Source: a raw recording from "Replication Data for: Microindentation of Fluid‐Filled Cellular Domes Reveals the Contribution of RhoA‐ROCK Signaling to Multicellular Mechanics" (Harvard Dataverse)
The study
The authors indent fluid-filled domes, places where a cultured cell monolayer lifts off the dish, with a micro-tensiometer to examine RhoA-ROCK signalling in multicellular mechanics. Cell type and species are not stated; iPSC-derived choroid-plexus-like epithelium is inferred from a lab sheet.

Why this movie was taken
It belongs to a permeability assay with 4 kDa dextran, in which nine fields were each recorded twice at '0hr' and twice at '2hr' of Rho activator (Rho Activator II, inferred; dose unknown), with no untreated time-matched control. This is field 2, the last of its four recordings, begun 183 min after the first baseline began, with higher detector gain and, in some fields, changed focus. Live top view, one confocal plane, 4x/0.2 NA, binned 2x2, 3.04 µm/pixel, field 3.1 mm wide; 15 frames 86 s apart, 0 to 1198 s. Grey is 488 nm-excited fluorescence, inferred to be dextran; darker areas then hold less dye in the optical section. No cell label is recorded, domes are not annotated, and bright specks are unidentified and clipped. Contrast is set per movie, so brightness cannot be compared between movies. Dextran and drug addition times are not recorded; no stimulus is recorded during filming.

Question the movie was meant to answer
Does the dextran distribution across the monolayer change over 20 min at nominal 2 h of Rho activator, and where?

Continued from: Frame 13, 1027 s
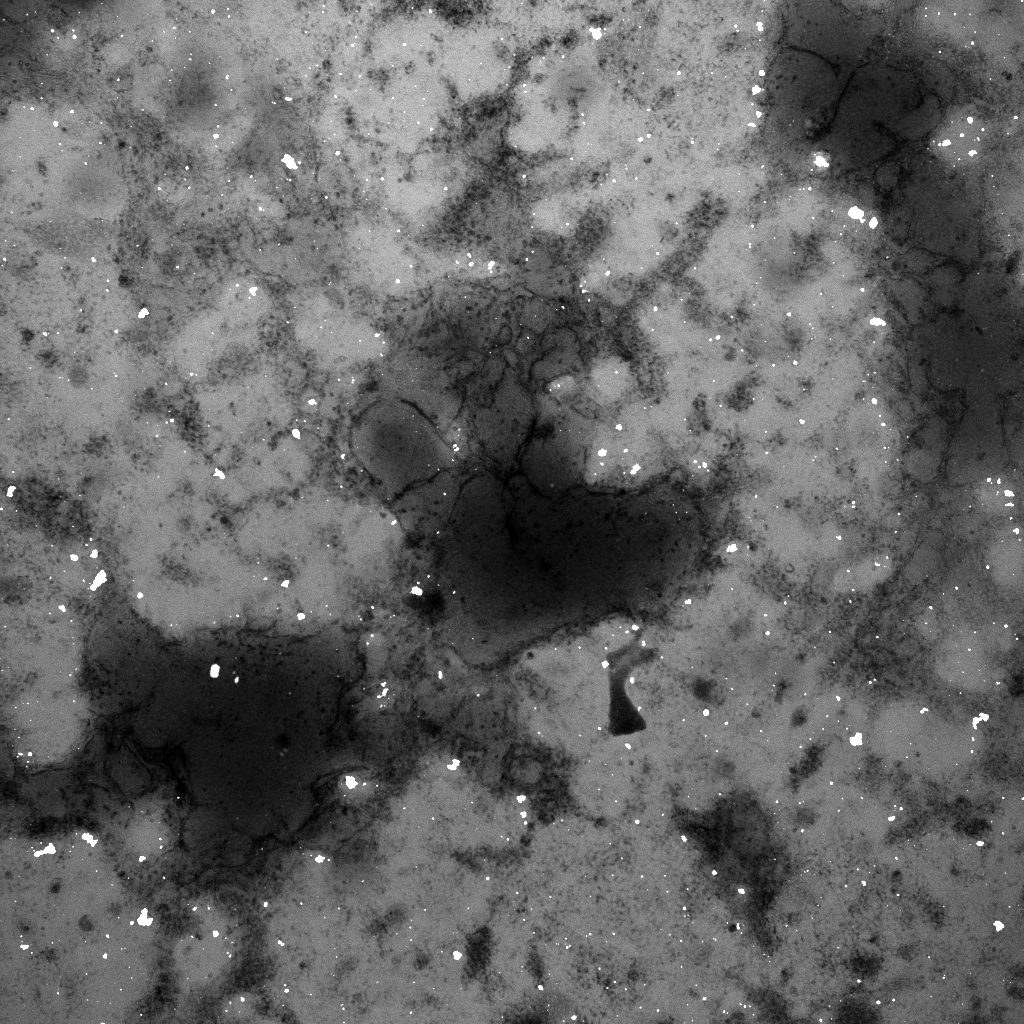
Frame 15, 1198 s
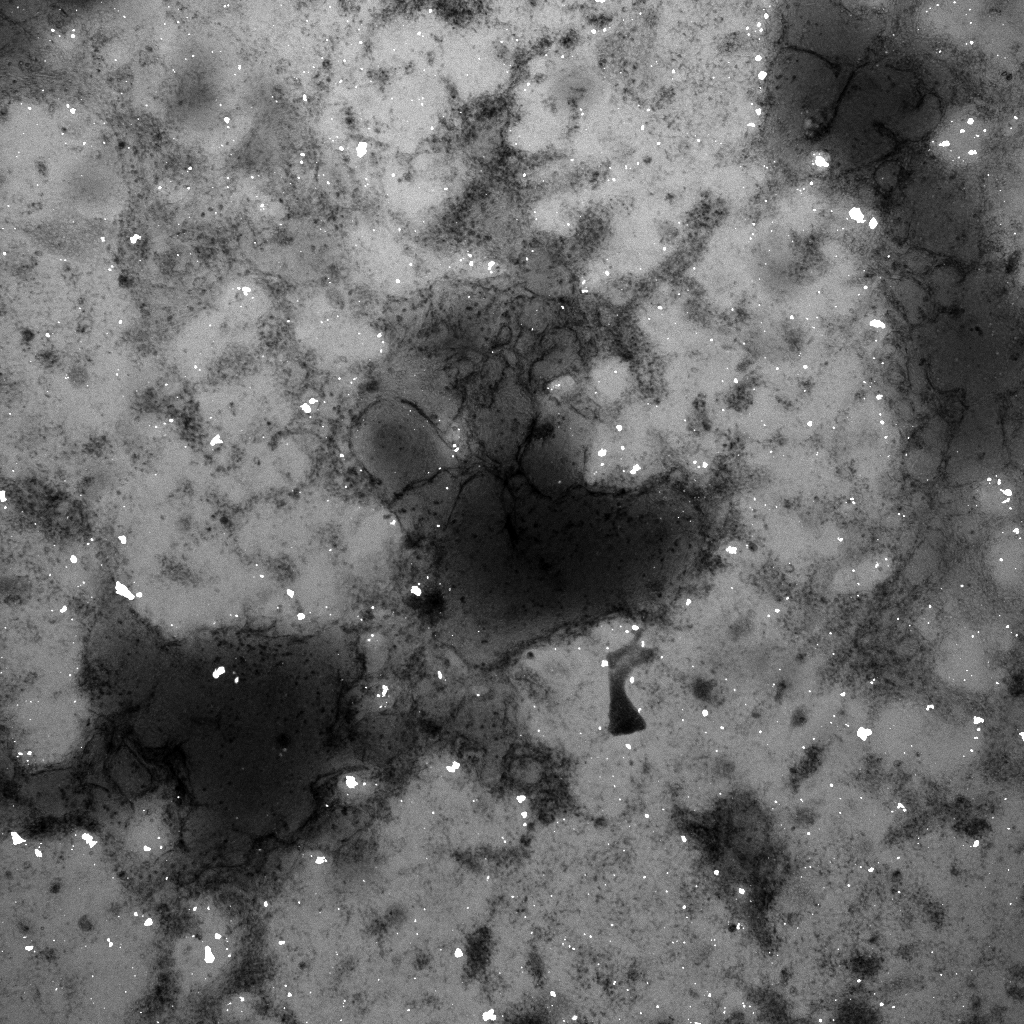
The epithelium ends the recording with its dye-poor compartments distinct but measurably less dark. Since the start, the darkest part of the lower-left presumed dome has brightened by about 27% relative to the dye-rich areas, that of the central lobe by about 19%, and the upper-right band by about 8%. Their outer outlines hardly shrink, and the folds and cell-scale stippling stay in place. At 20 min, free 4 kDa dextran would typically have spread over 500 µm, so open mixing is unlikely; a slow leak across restrictive junctions probably explains the rise. Slight sinking of the domes, or more dye light from outside the plane, could contribute, since dark cell clumps over the lower-left dome brighten too. Without an untreated control, neither the leak nor the stillness of the sheet can be credited to the activator.

The fluid keeps moving. The large particle beside the lower-left dome drifts about 60 µm away, then about 150 µm to the dome's corner. One upper-left particle covers about 110 then 150 µm, while another heads off at roughly right angles. The particle over the dome again only turns, as expected if tethered.

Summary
This system is probably an epithelial sheet that pumps fluid beneath itself. In dome-forming epithelia, that fluid lifts the sheet, tight junctions slow its escape, and cortical myosin, activated through RhoA-ROCK, carries the tension. Dextran outside such domes would enter only as fast as junctions allow.

From 0 s, broad dye-poor regions, probably domes, lie among dye-rich areas with cell-scale stippling. They keep their outlines to 1198 s, and the branching folds or cords move by no more than about 2 µm, so the sheet neither tears, collapses nor visibly contracts. Their interiors do not stay equally dark: from about 5 min they brighten slowly against the dye-rich areas. Free 4 kDa dextran should typically spread over 500 µm in 20 min, so open mixing is unlikely. A slow leak across restrictive junctions probably explains the rise; slight sinking of the domes or out-of-focus dye light could contribute.

The fluid is not still: loose particles wander up to about 300 µm between compared frames, in differing directions, while others remain attached.

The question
Partly answered. Dextran distribution does change, slightly and in the dye-poor regions. Relative to the dye-rich areas, the darkest part of the lower-left region brightens by about 11% at 513 s, 18% at 856 s and 27% at 1198 s; the central lobe by 7%, 12% and 19%; the upper-right band by about 8% in all. The lower-left core thus goes from about 15% to 19% of the brightness outside. The wedge and the folded area above the central lobe do not brighten this way, so it is not a general background rise. Particles do not report permeability.

The movie cannot say whether Rho activator caused this. Two other fields of the same late run brighten similarly in their darkest parts. A baseline recording of another field gains only about 2–3% in 9 min, and this field's own baseline shows no rise but lasts only 4 min. Addition times are unknown, there is no untreated time-matched control, and gain and possibly focus differ from baseline. The lower-left region was smooth and rounded at baseline and is scalloped and folded here, as if the dome had partly sunk, but changed focus may contribute. Whether the dark regions are fluid-filled domes is unproven.

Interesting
1. A particle cluster beside the upper-right dye-poor band drifts about 160 µm toward its margin by 856 s, next to another particle, and is in almost the same place at 1198 s. A raised dome wall may block it, or it may have stuck to cells or its neighbour. Confidence is low to moderate; tracer beads with z-stacks would test this.

2. Round, dye-rich pockets sit within or beside the dark regions, and one near the upper-right band holds several particles throughout. They may be hollows between raised lobes, where fluid and debris collect. Confidence is moderate for persistence, low for shape; z-stacks with a membrane label would show it.

3. The lower-left presumed dome gains dye faster than the central lobe, and throughout its area rather than from one edge. Its folded wall may leak more, at many junctions, or it may be settling. Confidence is moderate for the difference, low for the cause; z-stacks, plus washing dextran out and re-adding it, would separate these.

